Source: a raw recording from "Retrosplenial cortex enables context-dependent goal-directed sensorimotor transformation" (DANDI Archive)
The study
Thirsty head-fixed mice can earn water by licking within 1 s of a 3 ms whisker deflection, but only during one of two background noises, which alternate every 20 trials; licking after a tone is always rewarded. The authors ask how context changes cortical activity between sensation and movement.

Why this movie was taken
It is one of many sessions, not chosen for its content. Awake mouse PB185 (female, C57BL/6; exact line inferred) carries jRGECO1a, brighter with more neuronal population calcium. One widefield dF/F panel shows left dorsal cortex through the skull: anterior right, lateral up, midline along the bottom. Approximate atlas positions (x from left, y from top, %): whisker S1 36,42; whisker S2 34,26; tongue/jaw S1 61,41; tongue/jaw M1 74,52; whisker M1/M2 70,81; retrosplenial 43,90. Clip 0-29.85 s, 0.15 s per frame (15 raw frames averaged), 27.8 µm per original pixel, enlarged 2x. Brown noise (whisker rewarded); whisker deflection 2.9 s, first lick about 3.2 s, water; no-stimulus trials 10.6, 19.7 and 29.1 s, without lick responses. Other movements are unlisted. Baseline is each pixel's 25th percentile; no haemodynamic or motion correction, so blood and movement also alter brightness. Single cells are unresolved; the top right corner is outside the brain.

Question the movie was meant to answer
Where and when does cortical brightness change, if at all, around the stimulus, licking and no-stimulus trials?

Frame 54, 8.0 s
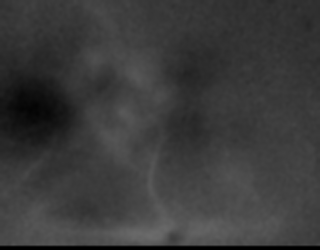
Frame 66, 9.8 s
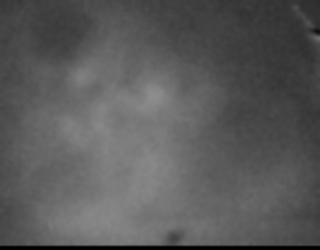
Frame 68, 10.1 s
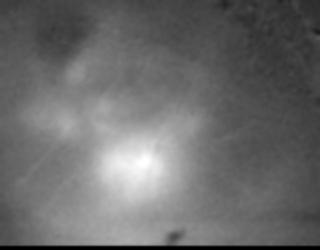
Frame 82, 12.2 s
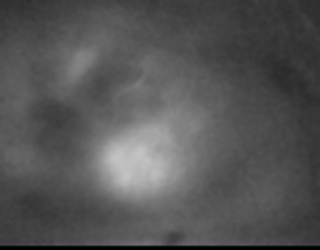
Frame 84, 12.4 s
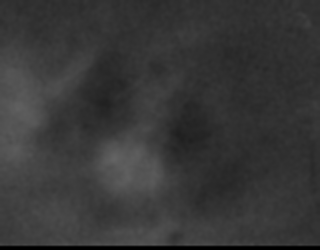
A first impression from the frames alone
Visual-area activations and silences share nearly one footprint, as if one population switches on and off. Seen: the area bright at 7.7 s is almost the area that is black at 8.0 s, and the later silences (18.9, 22.9, 28.7 s) centre on the same place with rounded, fairly abrupt borders. The 25.5 s activation overlaps it. At 28.9 s the dark core persists while limb cortex surges. The 14.4 s silence lies more medially, so the footprint is not always identical. Established: slow blood flow alone cannot reverse within about 0.15-0.3 s, and awake cortex can show local down-states. Inference: a local down-state after firing is one option. Another is loss of visual drive during a blink, eye closure or eye movement, since excitation light may reach the eye. The eye explanation is not in the notes.

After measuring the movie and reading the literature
Visual cortex brightens and darkens by turns
In awake mice the rear, probably visual, part of the cortex repeatedly brightens and goes dark within a fraction of a second over broadly the same territory, but this was seen in all three calcium-reporting mice examined and whisker cortex does it too at other moments, so it looks like ordinary local fluctuation of cortical activity rather than one special switching population.

What could not be tested comes first. The proposal that one population switches on and off needs spikes or single cells, and the eye explanation needs eye video; neither is available. The test that could be run, whether a silence follows a burst, came out against the proposal: 2 of 11 dips had a preceding rise, fewer than shifted data give, and across four clips 35 of 36 settings show no excess.

The flips themselves are real. Between 7.65 and 7.95 s the posterior patch falls from +1.6% to -1.7% while the rest of cortex hardly moves, and it is back within a second. The clip holds 11 such dips, and three further calcium clips hold 14, 14 and 10; the only calcium-insensitive clip holds none at that depth. Its fastest focal fall is 0.45%, against 3.1-3.4%. That control is one clip of one mouse, and noise-scaled thresholds do find small 'dips' in it. Blood is too slow (established knowledge), and image texture does not jump.

The shared footprint holds only on average. Rises and dips centre on the same place in three clips, but lie 0.79 mm apart in a fourth. Event by event, overlap is 0.03-0.67, with 0.26 for the headline pair, and dips match each other no better. The hard black rims come from the display running out of range; measured edges are about 1 mm wide. Averaging 15 raw frames cannot create a 3% fall but does blur its timing and hides anything faster than 3.3 Hz. Choosing a 30 s excerpt limits how far counts generalise. Subtracting the field median can exaggerate opposition between areas.

Nor is this special to visual cortex. Whisker cortex shows 32 dips in the four clips, 29 while visual cortex is not low, and 48 of 49 visual dips leave whisker cortex not low. A closed eye does not readily explain the whisker ones (inference). A shared territory is what any functional area would show through scattering skull (inference).

The best reading, limited to three calcium mice, is ordinary local fluctuation of awake cortex. Genuine down-states remain possible but unproven. The nearest known result opened is local wave activity in awake mouse cortex by voltage imaging (PMC10015011); local OFF periods (PMC4686423) and V1-wide alternation (PMC12894671) are also known. I found nothing about these dips in the passages of the source paper that I read. What is left as new is a description. Aligning dips to the pupil video that the authors recorded would be the cheapest next test.

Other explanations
1) Loss or change of visual drive by blink, eye closure or eye movement: about 15% as a cause of some posterior events; untestable here because eye video is not supplied. Against as a general cause: 32 whisker-cortex dips in the 4 calcium clips, 29 with visual cortex not low. Methods give 563 nm excitation; my word searches found no blink or shield passage, which is not proof of absence.
2) True local OFF/down-states: about 30%, nested in the main explanation. For: durations, median 0.45 s here, 0.15-0.3 s in the other three clips. Against: graded traces, no consistent rise-then-dip order, no electrical record. Dips are not consistently commoner late: first/second half 4/7, 6/8, 12/2, 4/6, so a drowsiness trend is not supported.
3) Blood volume or motion: below 5% for the fast focal component (speed; texture change; tdTomato amplitude). It may carry the slow decline and vessel pattern.
4) Display and baseline: causes the hard black borders; about 5% as the cause of the dips, since they survive subtraction of field median and slow baseline. That subtraction can deepen a dip when the rest of cortex brightens.
5) 3-5 Hz visual oscillation: about 5%. Not properly testable: 0.15 s frames put the limit at 3.3 Hz, and averaging 15 raw frames would blunt or alias it. Measured power is mostly below 1 Hz.

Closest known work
Nearest: PMC10015011 (opened, keyword passages): voltage imaging in mice; awake cortex has 1-4 Hz non-rhythmic activity with more local sources, sinks and saddles and fewer large plane or standing waves. Same: spontaneous local fluctuation in awake mice. Differs: voltage, wave statistics. Left as new: only the description of posterior dips in these jRGECO1a clips.
PMC4686423 (opened, keyword passages): TRN stimulation in awake mice induces local slow waves with OFF periods averaging 122 ms. Same: local silence is possible. Differs: induced, electrical.
PMC12894671 (opened, keyword passages): 5-Hz bouts in V1 and retrosplenial cortex, depolarisation followed by hyperpolarisation of the V1 pyramidal population. Same: V1-wide alternation. Differs: rhythmic; here visual and retrosplenial ROIs correlate at r=0.08 in the main clip, and retrosplenial cortex is not low in 35 of 49 dips.
Not opened, seen in search results: PMC5444901, PMC5593855, PMC9534749.

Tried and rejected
A check is invalid (array halved twice); redone as a check. Mean dip vs mean rise maps (overlap 0.47-0.90) choose frames from the same ROI and are partly circular; not relied on. Position test: no difference in main, other6, other2 (p 0.90, 0.15, 0.40), but other3 shows 0.79 mm (p=0.012, uncorrected), against a shared footprint in that mouse. Rise-then-dip order: not above chance at 35 of 36 threshold pairs over four clips; one pair in other2 gives 13 of 21, p=0.01, uncorrected. Visual-retrosplenial coupling: 14 of 49 dips with retrosplenial low; clear excess only in other2 (32% vs 12% of frames). In the deepest frame of other3 the half-depth area is 10.1 mm2, so not all dips are compact. An earlier statement of mine that dips grow in number and depth late in the clip is withdrawn: mean depth in the main clip is -2.51 early, -2.16 late, the late values limited by clipping. Checks used 0.05 s per frame for the laser movie; it is 0.1 s, so its durations and frequencies there are wrong and unused. Areas in a check are 4 times too small. Dip counts depend on smoothing (11 or 13 in the main clip).

